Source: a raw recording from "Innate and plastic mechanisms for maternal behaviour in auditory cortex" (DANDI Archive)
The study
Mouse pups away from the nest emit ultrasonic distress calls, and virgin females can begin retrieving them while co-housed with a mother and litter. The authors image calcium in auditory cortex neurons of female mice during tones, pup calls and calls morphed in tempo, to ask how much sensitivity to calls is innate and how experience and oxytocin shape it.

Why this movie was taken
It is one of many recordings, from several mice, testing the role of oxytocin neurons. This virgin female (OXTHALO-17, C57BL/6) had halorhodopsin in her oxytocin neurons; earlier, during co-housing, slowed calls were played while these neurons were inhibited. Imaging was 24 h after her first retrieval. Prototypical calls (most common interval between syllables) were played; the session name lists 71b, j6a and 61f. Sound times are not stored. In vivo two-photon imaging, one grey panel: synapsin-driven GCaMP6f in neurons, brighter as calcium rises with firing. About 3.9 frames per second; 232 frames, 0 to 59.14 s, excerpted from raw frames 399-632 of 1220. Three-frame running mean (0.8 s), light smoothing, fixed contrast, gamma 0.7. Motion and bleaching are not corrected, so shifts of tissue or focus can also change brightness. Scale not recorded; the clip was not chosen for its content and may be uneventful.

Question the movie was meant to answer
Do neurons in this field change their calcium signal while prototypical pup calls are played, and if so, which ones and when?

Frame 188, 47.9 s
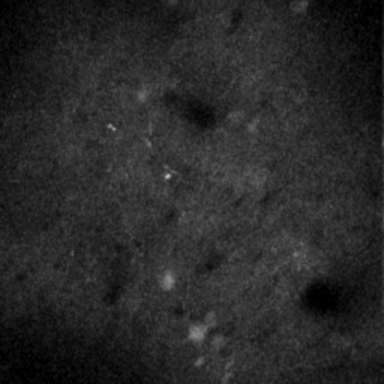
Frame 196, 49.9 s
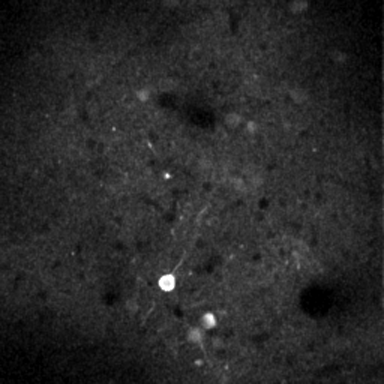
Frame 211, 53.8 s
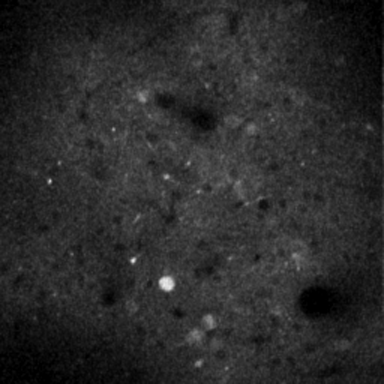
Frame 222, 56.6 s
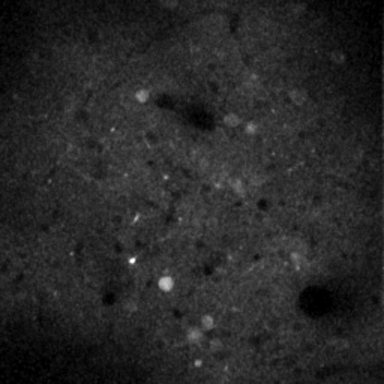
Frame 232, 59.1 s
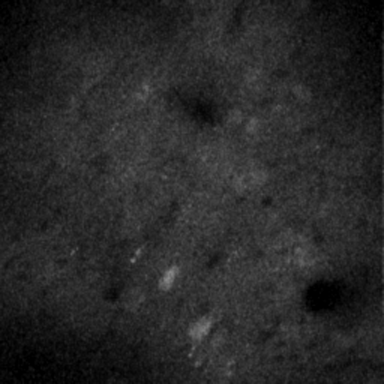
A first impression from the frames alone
A one-second, field-wide rise in neuropil calcium with no large somatic burst at its start. Notes 18-19 report a rise of almost a tenth at 53.3-53.8 s, a peak near 54.0 s and near-complete loss by 55 s. Dark profiles stay sharp and the other vessel's lumen does not brighten. The sheets at 53.8 and 54.0 s show many fine processes and puncta lit together. No soma in the plane jumps with it; the round neuron is decaying, and the far-end cell rises about 1 s later. Inference: an incoming axonal volley or subthreshold dendritic input reached the patch while driving few local somata. A call, a spontaneous cortical event or arousal could each do this.

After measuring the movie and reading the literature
Brief patchy flash of activity across auditory cortex
Once in 59 seconds, for less than a second, much of the imaged patch of auditory cortex brightened abruptly, most strongly on one side, in fine fibres and background and in a few cell-body-sized spots, but without stored sound times nobody can say from this clip whether a pup call caused it.

What triggered this event cannot be tested: sound times are not stored, there is no movement record, and the source paper could not be opened. What follows concerns one event in one of six movies.

A sudden, short brightening of much of the field near 53.8 s is real in the pixels. Masked, registered neuropil rises 15% between frames 209 and 212 and most of the rise is gone by frame 215. Among windows with little motion, a rise of 10% in three frames occurs in 2 of 99 here, both this event, and in 0 of 827 in the five other movies. Smaller rises of about 3-9% occur in all five.

Processing did not create it. The three-frame mean can only spread and lower it; undoing the mean puts the onset inside one raw frame. It is a single optical plane, not a projection. The excerpt matters more: 234 of 1220 raw frames cannot show how often it recurs.

Optical causes are unlikely but the controls are mixed. The right-hand lumen, one corner and one dark profile stay flat, shift is below 0.6 px, sharpness is steady, and the map does not resemble the focus shift at 21-23 s. Against this, the elongated vessel's lumen rises 27% and three dark profiles rise in the same proportion as their surroundings, which the first reader listed as a refuting sign. Out-of-focus light would do this (inference). A gain change would not give about 30% above and 5% below, or spare bright somata.

The statement that no soma jumps is too strong. Two dim ring-shaped profiles rise 73% and 48%, and nearly all their brightest frames in the clip fall in this event. The evidence for each is modest in single raw frames, passing the null limit in one of three, so I call them probable somata. Of six bright somata, five rise less than their surroundings or fall; the far-end cell slightly exceeds its surround at onset and climbs later.

An earlier peak on the right is measurable, but raster timing explains it, so I claim no wave.

The first reader's afferent or subthreshold volley is therefore only partly supported: synapsin labelling cannot separate axons, dendrites and local cells. Call, spontaneous event and arousal all remain open. Coherent neuropil transients are established in visual cortex (PMC5519560), variable spontaneous and tone-evoked ensembles in A1 (PMC6737089), and twitch-related activity in auditory cortex (PMC13326863). One untimed example adds little. Aligning all 1220 raw frames to the sound log would decide.

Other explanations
1. Spontaneous synchronous event, 0.35. For: 1 event in 59 s; smaller rises in 5 of 5 other movies. Against: nothing decisive.
2. Movement or arousal, 0.25. For: brief twitches are represented in auditory cortex (PMC13326863), and a subtle one need not shift the image. Against: under 0.6 px shift here, while larger shifts elsewhere in the clip lack such a rise. Needs face or pupil video; none.
3. Incoming axonal or subthreshold volley driving few local cells (first reader), 0.25 as the main component. For: puncta, short neurites, 5 of 6 bright somata not recruited. Against: two ring-shaped profiles rise with it; synapsin labelling mixes axons, dendrites and cells, so the test cannot be run here.
4. Light leak or gain change, 0.04. For: proportional rise in the elongated lumen and three dark profiles. Against: right lumen, a corner and one dark profile flat; dF/F0 varies along both axes; bright somata do not follow.
5. Axial shift, 0.03. Against: sharpness flat, map unlike the known focus shift.
6. Travelling wave, 0.05. For: (A-B)/F0 slope along x 0.15, 95% interval 0.11-0.19. Against: raster timing with a mid-frame onset would do the same; the strip test only weakly favours x as slow axis.

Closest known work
Nearest: PMC5519560 (passages opened). Neuropil responses in mouse V1 L2/3 (OGB, GCaMP6s) stronger and more reliable than neighbouring somata and coherent to at least 200 micrometres; it cites Kerr et al. 2005 on spontaneous neuropil signals that correlate with the electrocorticogram. Same: field-wide neuropil transient exceeding most somata. Differs: visual cortex, timed repeated gratings. Left as new: only one untimed example in auditory cortex.
PMC6737089 (passages opened): spontaneous and tone-evoked ensembles of pyramidal cells of highly variable size in mouse A1. Same: area, two possible triggers. Differs: somata with neuropil subtracted.
PMC13326863 (passages opened): spontaneous and sound-triggered whisker twitches represented in auditory cortex L2/3. Same: area, supports the arousal rival. Differs: neuropil corrected away, video available.
PMC8632658 (passages opened): spontaneous and whisker-evoked GCaMP6f/voltage and LFP in barrel cortex.
PMC8387235 (opened): single-unit pup-call playback; no neuropil passage shown.
PMC5614559 and PMC10499203 (opened for 'neuropil', no match): abstracts only, on thalamic axons in auditory cortex and on locomotion coding.

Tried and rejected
Gain or light leak: rejected on the top-to-bottom gradient and non-following somata, despite proportional rises in the elongated lumen and three dark profiles. Focus shift. Travelling wave: raster timing is simpler. Recurrence of the pattern at 14.3 s: correlation 0.09, within null. The 21% rise in rec_15981232 as replicate: motion. My first statement that the far-end cell rose no more than the neuropil: corrected, 19% against 12% in its annulus.

